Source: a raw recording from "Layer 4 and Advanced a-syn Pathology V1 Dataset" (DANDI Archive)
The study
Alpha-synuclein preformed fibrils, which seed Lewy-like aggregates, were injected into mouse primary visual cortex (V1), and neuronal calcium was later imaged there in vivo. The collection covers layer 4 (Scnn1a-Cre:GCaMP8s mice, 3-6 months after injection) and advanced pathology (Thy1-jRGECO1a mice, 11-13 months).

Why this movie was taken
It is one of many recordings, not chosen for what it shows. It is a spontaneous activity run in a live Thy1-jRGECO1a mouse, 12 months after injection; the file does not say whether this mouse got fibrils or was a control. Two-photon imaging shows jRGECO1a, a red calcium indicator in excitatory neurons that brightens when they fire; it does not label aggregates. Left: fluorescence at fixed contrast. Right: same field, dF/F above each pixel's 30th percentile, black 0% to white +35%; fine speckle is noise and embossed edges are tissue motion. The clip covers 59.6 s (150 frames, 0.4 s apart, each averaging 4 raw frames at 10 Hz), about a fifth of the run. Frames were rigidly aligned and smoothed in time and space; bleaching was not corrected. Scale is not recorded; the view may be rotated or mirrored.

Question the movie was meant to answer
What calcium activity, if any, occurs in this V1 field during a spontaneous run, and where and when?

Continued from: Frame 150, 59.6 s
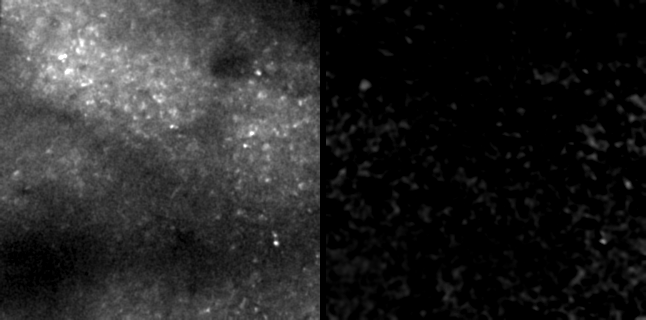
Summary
Excitatory V1 neurons, with no stimulus delivered, show two overlapping patterns in jRGECO1a: a diffuse neuropil signal from many axons and dendrites, and brief brightening of single compact units. Calcium entering with spikes brightens the indicator, and clearance halves it in about 0.11-0.18 s in these mouse lines [PMC6181368], so signals lasting much over a second imply continued firing.

The shared signal swells early (1.2-1.6 s), again at 7.2 s, and locally beside the oval at 10.4 s. A soma-like unit fires while its surroundings dim (20.4-21.2 s). A lull (22.4-24.8 s) gives way to a nearly simultaneous field-wide activation that gains about 20%, peaks at 26.0 s and collapses to a second, shallower low at 28.0 s. Activations around 30.4, 34.0, 36.0 and 38.4-40 s are short or patchy. Longer ones, at about 45.2-48.0 and 50.4-54.8 s, shift between regions. A low at 56.0-57.6 s matches the lull near 24 s, and a 9% rebound at 58.8 s is fading at the end.

Synaptic drive probably shapes these cycles. The tissue leaves its usual plane before about 3 s, at 17.2-20.8 s (farthest at 19.2 s), briefly near 29.6 and 32.4 s, at 50.4-53 s, and slightly from 56.8 s. It is steady at 26.4-28.8, 33.2-36.0 and 37.2-50 s. Bleaching deepens late lows.

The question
The movie answers it in part. Spontaneous activity very probably occurs, as intermittent neuropil swells seen in every region and sparse, staggered firing in the oblique band, its dimmer neighbouring tissue, the punctate cluster below the oval and the field edges. The far dim zone looks weakest partly because dim areas are damped in dF/F. The best evidence for spiking is units that rise and decay independently of neuropil while focus is steady: near the oval at 10.0-10.8 s, in the band at 26.4 and 36.4 s, and in the band's end, cluster and edge at 38.4-41.2 s. One edge unit fires at 36.0, 39.6 and 58.8 s. Units at 0.4-3 s, 17-20 s and 52-53 s are less secure, because they shine during depth shifts.

The swings are more than focus: from 26.0 to 28.0 s the diffuse signal falls 15-20% while static puncta change by only a few per cent in an unchanged plane. Part of the diffuse signal is out-of-focus light, since the dark oval swings too, so its exact location is uncertain. Exact cell identities, event counts and amplitudes are unresolved. Nothing here tests an alpha-synuclein effect.

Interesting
1. Activity turns over between regions during steady focus: cluster and far edge at 45.6 s, the band's near end and dimmer tissue at 46.8 s, dimmer tissue and far dim zone at 48.0 s, with one cluster unit raised throughout to 49.2 s. Shifting local drive could cause it. Confidence is moderate for the turnover and low for its source, because the differences are only 2-6%. The cluster is not reliably the last to fall silent, and it sinks deeper than the band in the full lulls. A longer recording with a calcium-insensitive reference fluorophore would test this.

2. The whole field swings within seconds (24.8-28.0, 33.2-36.8, 54.8-58.8 s), which could reflect cortical state or arousal. In other work, neuropil calcium follows the local field potential under anaesthesia [PMC9950142]. I am confident of the swings and moderately confident of a neural origin, because static puncta do not dim in proportion and blood-related changes in V1 average about 1% [PMC12119086]. Pupil, running and local field potential recordings, with vessel imaging, would test it.

3. The bright pair persists through lulls and weakens in dF/F when neuropil rises (25.6, 59.6 s). It may be lipofuscin or lysosomal jRGECO1a, which is bright but unresponsive in other work [PMC4846379, PMC6181368], rather than active neurites. Confidence is moderate for movement, low for identity. Spectral or lifetime imaging, then LAMP1 staining, would identify it; aggregates would need phospho-synuclein staining.

